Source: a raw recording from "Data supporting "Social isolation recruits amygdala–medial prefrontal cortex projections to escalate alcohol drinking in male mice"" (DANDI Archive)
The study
The authors ask how social isolation and the pathway from the basolateral amygdala (BLA) to the medial prefrontal cortex affect alcohol drinking and neural responses to alcohol and social contact in male mice.

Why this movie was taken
It is one of many miniscope recordings made before or during isolation, here before. Freely moving male mouse Cohort9-M4-2 (P82) is in a cued task with 15% alcohol and water. BLA neurons carry GCaMP7f, brighter when a neuron is active, imaged by one-photon miniscope through a GRIN lens. Left: background-filtered fluorescence. Right: rise above each pixel's 25th percentile in this clip, a difference, not dF/F. The clip runs 0-59.7 s (200 frames, about 0.3 s apart, each averaging 3 raw frames), an excerpt of a longer session. At 9.8 s a cue light (trial 14 of 30) signals about a minute of access to both bottles. Recorded licks: 28 for alcohol from 17.9 to 21.0 s, none for water. The 8-bit source looks band-pass filtered; motion and bleaching were not corrected, so shifts can mimic signal. Scale not recorded; the picture may be rotated or mirrored. The excerpt was not chosen for its content and may be uneventful.

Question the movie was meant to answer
Does the activity of BLA neurons change around the cue or drinking, and if so when and in which cells?

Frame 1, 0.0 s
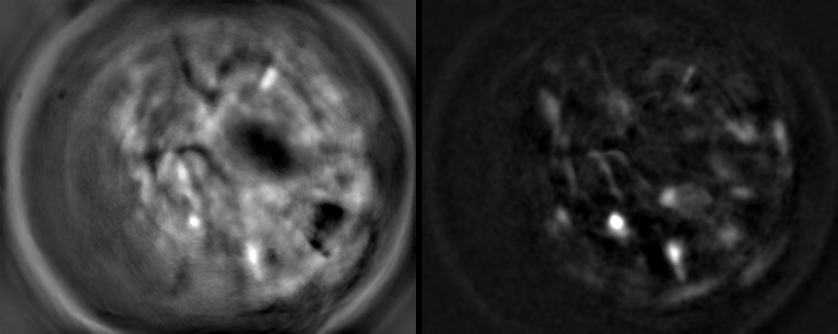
The basolateral amygdala is at work here in an awake mouse, about ten seconds before the cue light. In rodents, most of its neurons are glutamatergic principal cells that fire sparsely under strong local inhibition. They help link cues to the value of what follows, and some project to the medial prefrontal cortex, though nothing here identifies which cells do. When a neuron spikes, calcium enters through voltage-gated channels and GCaMP7f brightens, then fades over roughly a second or less after a brief burst, so the signal is a slow, indirect record of firing. The cue and the later alcohol licks will test whether particular cells change their activity.

At this moment activity looks sparse and uneven. Two compact, soma-like sources stand far above their own low levels, one near the looping vessel and one farther toward the field's edge, so these neurons have probably just fired. A third is moderately raised beside a broad, dim patch, perhaps an out-of-focus cell or neuropil. Most other tissue is near its low level. The dark branching lines are probably blood vessels, where haemoglobin absorbs light; thin arcs along them in the difference image suggest slight tissue displacement, so faint rises there are not good evidence of firing. This pre-cue activity cannot be a response to the coming trial's light.

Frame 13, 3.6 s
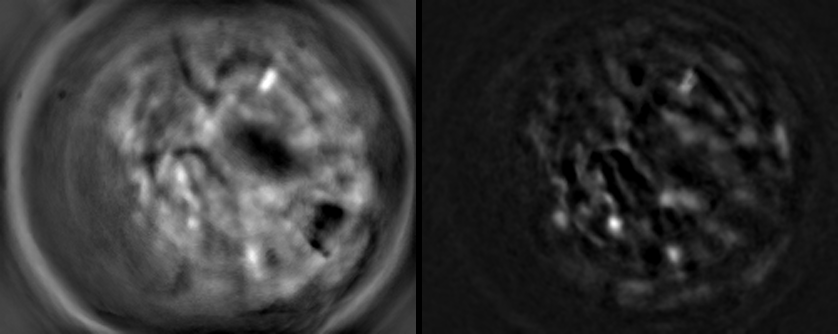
One BLA neuron fires and partly quiets before the cue, while the two strongest cells wind down. The newly active cell, a compact source on the far side of the looping vessel cell from the edge-ward one, is already raised at 0.0 s, doubles by 0.9 s, holds until about 1.2 s, then falls back by 3.6 s to roughly where it started, still above its later low level. A quick rise and slower fall fit a short burst, with calcium then cleared by pumps and buffers. The two initially bright cells dim gradually, losing about a third of their signal over the interval. That is more slowly than expected after a single brief burst, so they probably kept firing at a falling rate or began with a large calcium load. The moderate source dims slightly and its broad neighbour changes little. These staggered time courses suggest separate spontaneous activity rather than one shared event.

From 3.0 s the vessel outlines reverse from bright to dark in the difference image, so the tissue has shifted, perhaps as the mouse moved; the new streaks beside them are not evidence of firing. The dimming of these three cells outlasts that shift and is real.

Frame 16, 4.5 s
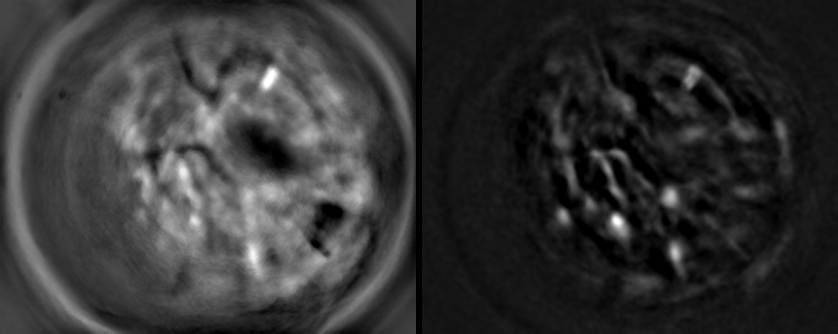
The moderately active BLA neuron raises its firing, still more than five seconds before the cue. Its compact source brightens by 3.9 s, when the vessel outlines nearly vanish and displacement is therefore least, and it is about half as strong again by 4.5 s. The broad patch beside it fades in step with the tissue movement, so its loss says little about firing.

The looping-vessel cell stops declining and begins to climb at 4.5 s. By 4.2–4.5 s the vessels have gone from dark to bright outlines again, so the tissue has swung back, but the climb remains once that displacement is allowed for, which suggests fresh spikes. The edge-ward cell looks brighter and more elongated, yet it only holds its level. The cell on the far side still shows a modest signal, perhaps from residual calcium or low-rate firing.

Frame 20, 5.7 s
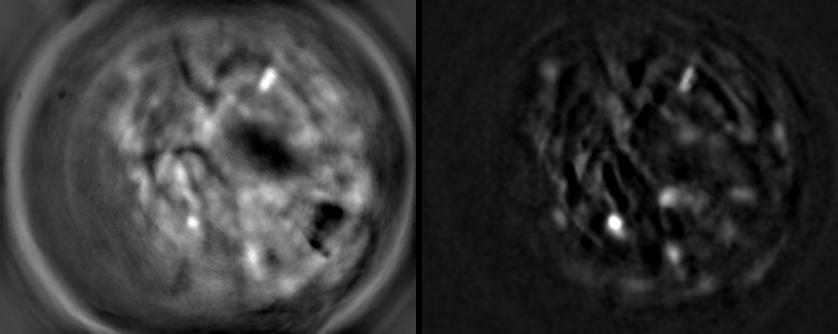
The neuron beside the looping vessel fires a strong fresh burst about four and a half seconds before the cue. Its signal above its low level climbs by about 70% between 4.2 and 5.4 s, back to the level at which the clip opened, and begins to fall at 5.7 s. The display is already near its limit for this cell, which hides much of the gain. Displacement is small from 4.8 to 5.4 s and the cell brightens in the raw fluorescence too, so new spikes must be adding calcium faster than it is cleared. Its earlier slow decline was therefore not the end of its activity, and it can burst strongly without the light.

The moderate neuron also stays active, little below its own peak at 4.8 s. The edge-ward cell holds steady until the last frames and the far-side cell fades slightly. The broad patch beside the moderate neuron reappears only as far as the tissue returns, so it gives no clear sign of renewed firing.

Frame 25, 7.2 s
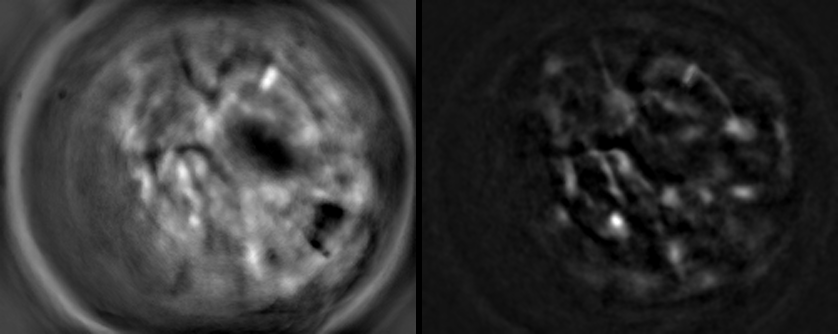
Different BLA neurons become active about three seconds before the cue, as the looping-vessel cell's burst winds down. One lies beyond the dark central area from the looping-vessel cell. Its compact source is faint at 6.3 s, clear at 6.6 s and stronger by 6.9–7.2 s. A second, elongated spot toward the dark gap near the field's edge rises from about 5.7 to 6.6 s. Vessel outlines are faint at 6.6–6.9 s and the rises remain once displacement is allowed for, so firing is the likely cause. The looping-vessel cell stays strongest but loses about a quarter of its signal between 5.7 and 7.2 s, as expected when spiking slows.

The broad patch beside the moderate neuron resolves by 6.6–6.9 s into a compact spot, so it probably includes a separate cell rather than only neuropil.

The edge-ward cell keeps a compact signal and goes on fading slowly. By contrast, a rod-shaped, steadily bright source near the vessel on the far side of the dark central area shows mainly as an outline in the difference image, as expected when a bright structure shifts. The moderate neuron's slight dimming continues through the settled frames, so it probably slows its firing.

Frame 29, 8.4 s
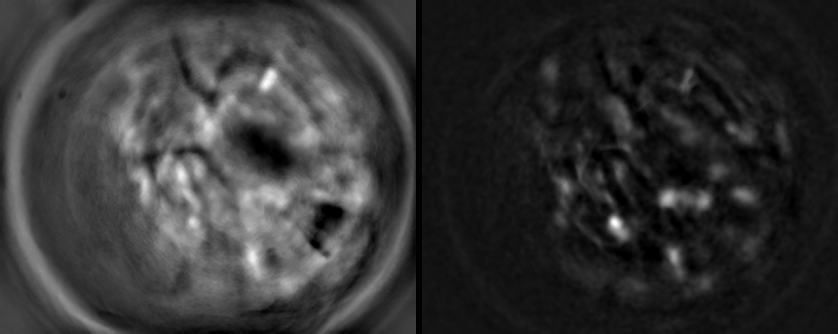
Activity in the BLA shifts between cells while the cue is still more than a second away. The neuron that became active beyond the dark central area slows: its compact source is clear at 7.2–7.5 s and dimmer at 7.8–8.1 s, when displacement is small. It loses less than half of what it gained and then holds, so a burst has probably given way to continued lower-rate firing.

Two neighbouring cells between the looping-vessel cell and the dark gap near the field's edge do the opposite. The one nearer the gap gains signal by 7.5–8.1 s. The other, the moderate neuron, turns upward after 7.8 s and is about a third stronger by 8.4 s. Both are probably firing more, and dim signal between them may be neuropil or out-of-focus cells. A fainter source between the gap and the dark central area emerges, possibly another weakly active neuron. The looping-vessel cell stays brightest and nearly level, supporting sustained firing. This baseline turnover means that one cell brightening after the light would not alone demonstrate a cue response.

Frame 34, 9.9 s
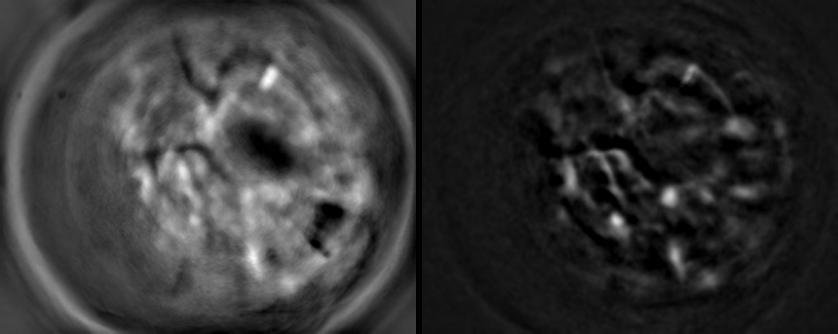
The cue comes on at the very end of this interval, and the BLA shows no secure response to it yet. The main change comes before the light. The moderate neuron strengthens from 7.8 s to a peak at about 9.3 s, when it nearly matches the fading looping-vessel cell, and its rise of roughly 70% in 1.5 s fits a fresh burst. Its neighbour nearer the dark gap dims slightly from 8.7 to 9.6 s. Because the two lie side by side and displacement is small, their divergence suggests that one is slowing its firing while the other speeds up. A faint source between the gap and the dark central area also grows, while the cell beyond the dark central area stays level, still raised.

The moderate neuron's burst starts two seconds before the cue and has passed its peak when the light comes on, so it cannot be a response to it. At 9.9 s the vessel outlines abruptly become strong, so the tissue has jumped, perhaps because the mouse moved or oriented toward the light. Changes in that frame are unreliable, and about 0.1 s leaves little time for a calcium response to build.

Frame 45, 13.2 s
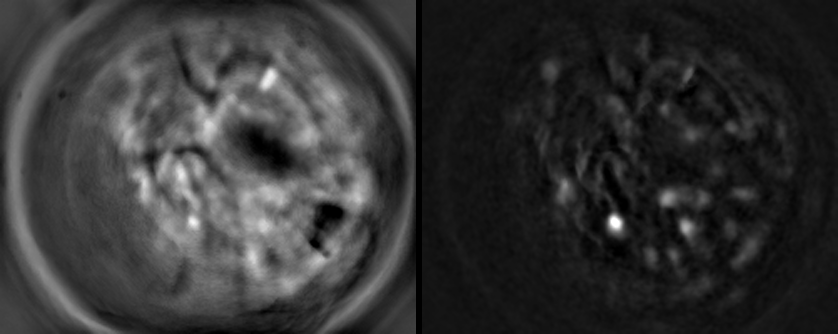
Three BLA neurons begin to brighten about a second after the cue, without a population-wide rise. The cell beside the looping vessel holds at about its pre-cue level until 10.8 s, climbs from 11.1 s, nearly doubles by 12.0 s and remains high at 13.2 s. A small neighbour beside the edge-ward source appears from about 11.1 s and peaks at 12.3 s. Another compact source, on the edge-ward side of the moderate neuron, rises by 11.1 s, holds, then brightens sharply again from 12.9 s. The last two were near their lowest level before the light. All three rises remain once displacement is allowed for, so spikes are probably adding calcium faster than it is cleared.

These are candidate cue responses. In mice trained on a reward cue, BLA principal-cell activity comes to follow the cue (PMC7529459), so a response here would be plausible. However, the looping-vessel cell only regains the level it reached at 0.0 and 5.4 s without any light. One trial also cannot separate light from movement, arousal or spontaneous bursting. The moderate neuron meanwhile continues a decline that began before the light. No licks have been recorded yet, so drinking cannot explain these changes.

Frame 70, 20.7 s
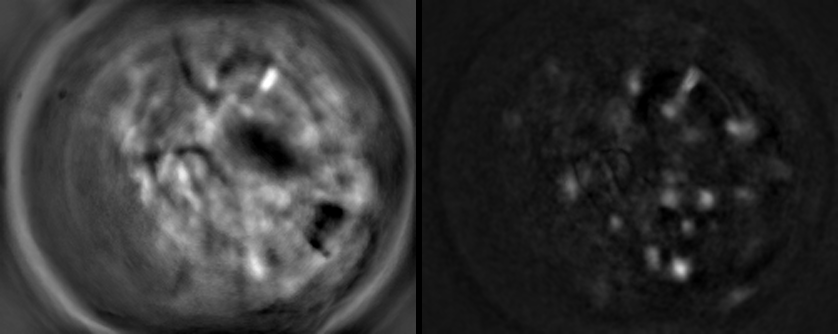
The BLA's activity shifts from one set of cells to another as the mouse begins drinking. The looping-vessel cell fades steadily and is already well down by 16.8 s, before the first lick at 17.9 s, so its burst was not driven by alcohol intake. The source on the edge-ward side of the moderate neuron peaks at about 13.8 s and then declines. The neuron nearer the dark gap rises by 14.4 s and stays active into licking. A source beside the moderate neuron, toward the dark central area, rises to a peak at about 16.5 s. All of these changes begin before drinking.

Two neighbouring cells near the field's edge are the clearest drinking candidates. One, the small neighbour of the edge-ward source that first rose after the cue, is still half-active and climbs again from 18.0 s, within about 0.3 s of the first lick. It peaks at 19.2–19.5 s and fades while licking continues. The other is at its low level until 18.6 s, then climbs steadily and is the brightest compact source at 20.7 s, when displacement is small. Taste, reward or licking movement could recruit them, but so could chance bursting.

The rod-shaped, steadily bright source also brightens before licking, then declines. Because vessel outlines are faint at 16.8 s, sideways movement alone explains this poorly, so it may include an active neuron, although focus changes remain possible.

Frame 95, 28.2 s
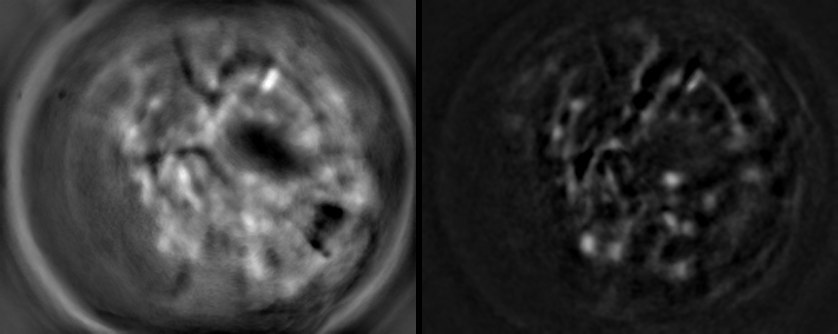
The BLA hands activity on to new cells after the last lick at 21.0 s. The drinking candidate that was brightest near the field's edge peaks at 21.9 s, nearly a second after that lick, is weaker by 23.1 s and about half as strong by 25.8 s. This would fit spiking that falls once alcohol intake stops, though a burst ending by chance would look the same. The other candidate, already fading during licking, brightens again around 22.5–22.8 s without any lick, which weakens a simple link to drinking.

Between the first candidate and the moderate neuron, an elongated source rises from 24.0 s and peaks at about 25.2 s. Its neighbour, already weakly active during licking, follows about a second later and peaks by 25.8 s, and both then fade. A faint source beside the moderate neuron, toward the dark central area, strengthens by 27.0 s and stays high, while two more cells near the edge below the looping vessel emerge from about 27 s and are clear by 28.2 s. Displacement is strong but similar at 27.0 and 28.2 s, so movement poorly explains this last pair, which probably began firing. These rises start three to six seconds after licking, too late for a direct taste response; delayed effects, behaviour or spontaneous turnover remain possible.

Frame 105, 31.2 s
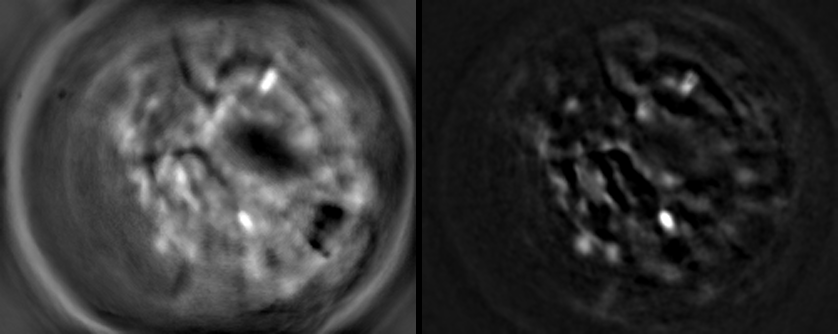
One BLA neuron fires an abrupt, strong burst more than nine seconds after the last lick, while its neighbours wind down. The elongated source, the same one that brightened around 24.6 s, stays at a low plateau through 29.7 s, jumps by 30.3 s, is brighter still at 30.6 s and reaches about three times that plateau by 31.2 s. Displacement is steady or easing at first, and the gain persists through the tissue jump at 31.2 s once that is allowed for. The cell also brightens clearly in the raw fluorescence, so spiking is the likely cause. Its close neighbour has not joined in by 31.2 s, which shows that light spilling from the burst is slight.

The pair below the looping vessel peaks together around 28.8–29.1 s and then dims slowly. The source toward the dark central area also declines from 28.8 to 30.6 s, consistent with slowing spikes and calcium clearance.

The elongated cell has now burst twice without drinking, so its timing fits spontaneous activity or unrecorded behaviour better than alcohol taste.

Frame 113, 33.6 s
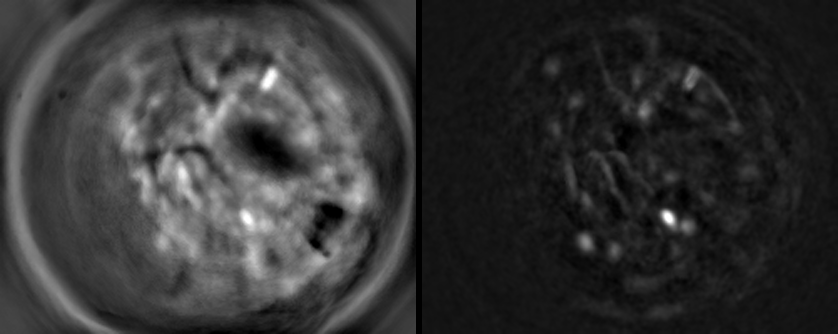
The BLA neuron that burst at 30.3 s keeps a high calcium load for about three seconds, and its close neighbour now becomes active too. The elongated source holds its peak through 32.4 s, when the tissue is nearly still, and is about a fifth weaker by 33.6 s. One brief burst should have decayed further, so repeated spikes are probably sustaining it, now slowing.

The neighbour stays low at 31.2–31.5 s, while the elongated cell is already at full strength. It more than doubles by 32.4 s and is still raised at 33.6 s. The rise remains once displacement is allowed for, and the delay of more than a second is hard to explain by spilled light, so it is probably real firing. This pair also brightened in that order, about a second apart, around 24.6–25.8 s, so common drive with a delay or a link between the cells is possible, as is chance.

The pair below the looping vessel dims steadily, the cell nearer the field's edge faster than its partner. By now the mouse is over twelve seconds past its last lick, so direct taste is an unlikely trigger.

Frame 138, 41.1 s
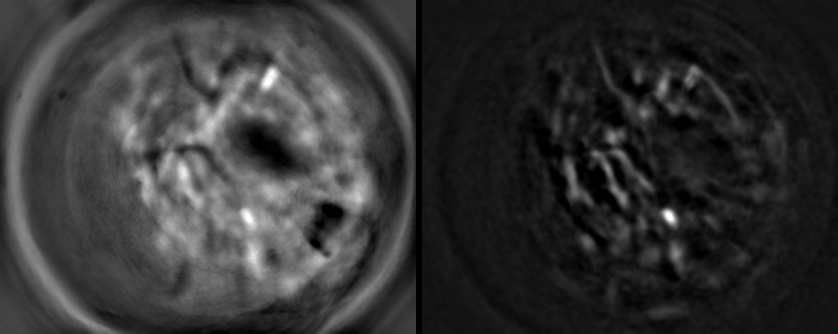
The edge-ward BLA neuron fires strongly again nearly fourteen seconds after the last lick, and activity then spreads to different cells. On the edge-ward side of the elongated source, a compact cell brightens from 34.5 s, is bright by 34.8–35.1 s, in the raw fluorescence too, stays high through 37.2 s and then dims. It sits where the edge-ward cell was strong as the clip opened, between the two drinking candidates but separate from both. Displacement is small at first, so repeated spiking is the likely cause. This cell was thus nearly silent during drinking and strong before and after it.

A cell at the crown of the looping vessel rises from 34.8 to 36.3 s, as a small cell near that vessel does by 36.6 s, and a source adjacent to the crown cell joins by 38.7–39.6 s. More small cells between that vessel and the elongated source emerge by 38.4–39.9 s, when the tissue is nearly still at the end, so they are probably firing.

The elongated cell declines through 39.9 s, consistent with slowing spikes, then turns upward from 40.8 s. The rise holds through the strong tissue jump once displacement is allowed for, so its firing is probably resuming.

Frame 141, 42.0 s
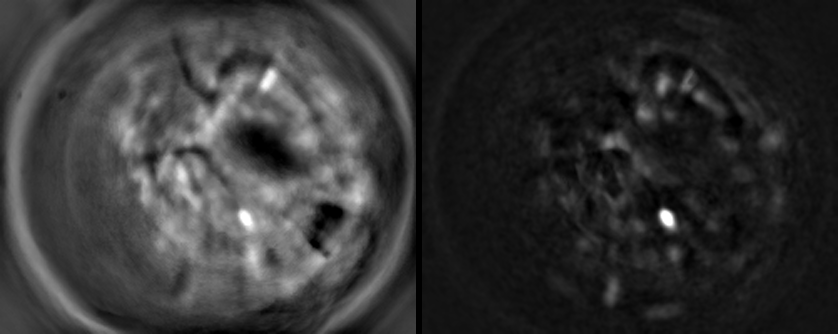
The elongated BLA neuron is firing strongly again, about 20 s after the last lick. It brightens further by 41.4 s and is the strongest source at 41.7 s, in the raw fluorescence too, when the vessel outlines almost vanish. Displacement therefore cannot account for it, and its high signal at 42.0 s fits repeated spikes still loading calcium. This is its third episode without drinking, so direct taste is an unlikely driver. Spontaneous bursting or an unrecorded behaviour fits better. Its close neighbour, which followed it in the two earlier episodes, stays low this time, so the two are not firmly coupled.

The pair at the crown of the looping vessel and a few sources across the dark central area stay modestly raised as the tissue settles, so they are probably active but not joining a sharp shared burst. A small source near the field's edge, beyond the elongated cell, strengthens from 41.1 to 41.7 s and persists once displacement is allowed for, so it is probably firing.

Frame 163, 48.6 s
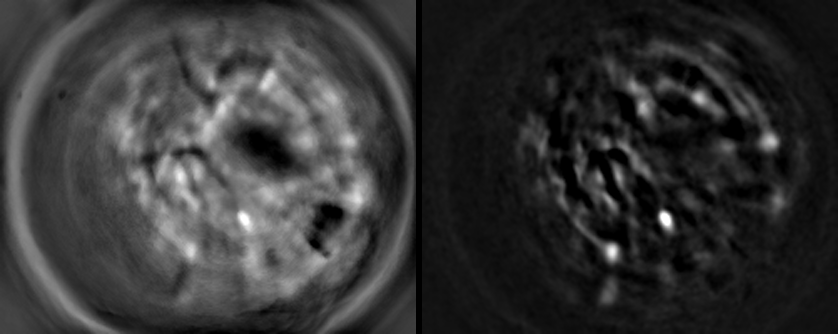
The BLA recruits another neuron about 24 s after the last lick, while the elongated cell stays active. Near the field's edge below the looping vessel, a compact source is faint at 44.1 s, clear at 45.3 s and strong by 46.5 s, in the raw fluorescence too. It stays high through 47.4 s despite a change in displacement, so spiking is the likely cause. It is one of the pair seen around 28 s; its partner does not rise with it this time, so the two do not always fire together.

Across the dark central area, another cell strengthens by 43.2 s and remains bright at 44.1 s, when the tissue is nearly still, and beyond, consistent with repeated firing. The elongated cell holds a plateau for about five seconds and then weakens slightly from about 46.5 s, probably as its spiking slows. The vessel-crown pair fades slowly, and a diffuse patch beside that vessel grows, perhaps out-of-focus cells or neuropil.

These staggered changes, with no licks, favour spontaneous turnover or unrecorded behaviour. The strong shift at 48.6 s makes weaker signals there unreliable.

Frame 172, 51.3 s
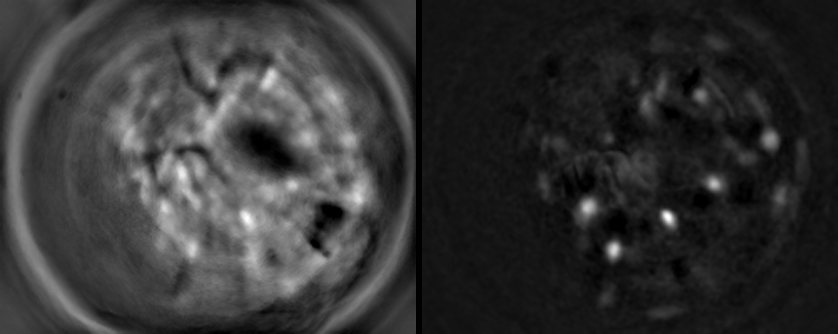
Two more BLA neurons become active about 30 s after the last lick, while the cells already firing largely keep going. The first, between the dark central area and the dark gap, is faint at 49.5 s and brightens through 50.4 s to a compact spot by 51.0–51.3 s. It is brighter at 50.4 than at 49.5 s under similar displacement, so renewed spiking explains the rise better than movement. The second lies between the looping vessel and the edge cell recruited around 46 s. It builds from about 49.2 s and is strong by 51.3 s, in the raw fluorescence too, and the rise remains once displacement is allowed for. Only the edge cell belonged to the pair seen around 28 s; this neighbour is a different neuron, so the same two cells are not simply repeating together.

The elongated cell loses about a quarter of its signal, probably as its firing slows. It, the edge cell and sources across the dark central area persist as the vessel outlines fade, supporting real activity. Without licks, this fits ongoing turnover or unrecorded behaviour.

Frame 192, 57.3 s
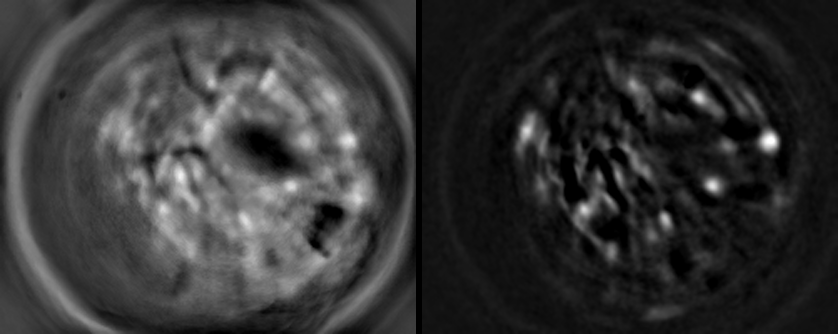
The BLA shifts activity again, 30–36 s after the last lick, as the cells that had led wind down and two others rise at opposite sides of the field. The elongated cell and the two cells below the looping vessel that were recruited around 46 and 51 s stay strong at 52.2 s, then dim gradually, and all three are clearly weaker by 56.4 s. This slow decline fits falling spike rates, with calcium clearance overtaking entry.

Across the dark central area, the cell near the edge that rose around 43 s brightens again between 54.3 and 56.4 s, in the raw fluorescence too. On the opposite edge, beyond the looping vessel, another source is faint at 52.2 s and clearly stronger by 55.2–56.4 s. Displacement looks similar from 54.3 to 56.4 s, so renewed spiking is the likely cause of both gains. Their overlap in time could reflect shared input or chance. A small source between the dark central area and the edge cell is also modestly raised from about 52.5 s.

With no licks recorded, turnover or unrecorded behaviour still fits best. Dark vessel outlines return strongly at 57.3 s, so sizes and dimmings in that frame are unreliable.

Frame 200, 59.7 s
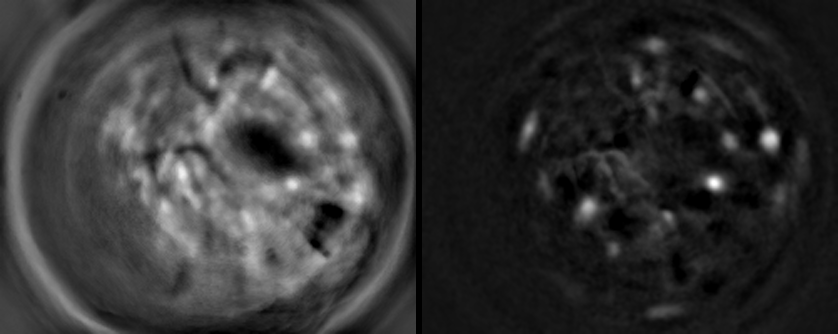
A weakly active BLA neuron fires more again as the clip ends, almost 39 s after the last lick. Between the dark central area and the bright edge cell, a compact source is faint through 58.5 s and clear by 59.4–59.7 s, brighter in the raw fluorescence too, so renewed spiking explains it better than the slight displacement. It had stood nearly as high around 53–55 s before fading, so this is a return rather than a new recruit. The edge cell beside it dims only a little, and the neuron between the central area and dark gap becomes strongest and stays so, suggesting continued spikes. The source beyond the looping vessel fades gradually instead, so the two cells that rose together now part, weakening the case for a lasting shared drive. The cell below that vessel dims and then rebounds at 59.7 s as vessel outlines return, so its rebound is not secure.

Across this trial, different cells rise before the cue, after it, near licking and long after. Three cells that brightened about a second after the cue and the field-edge pair around licking remain candidates for cue or drinking responses, but separating them from this turnover would need repeated trials and motion correction.

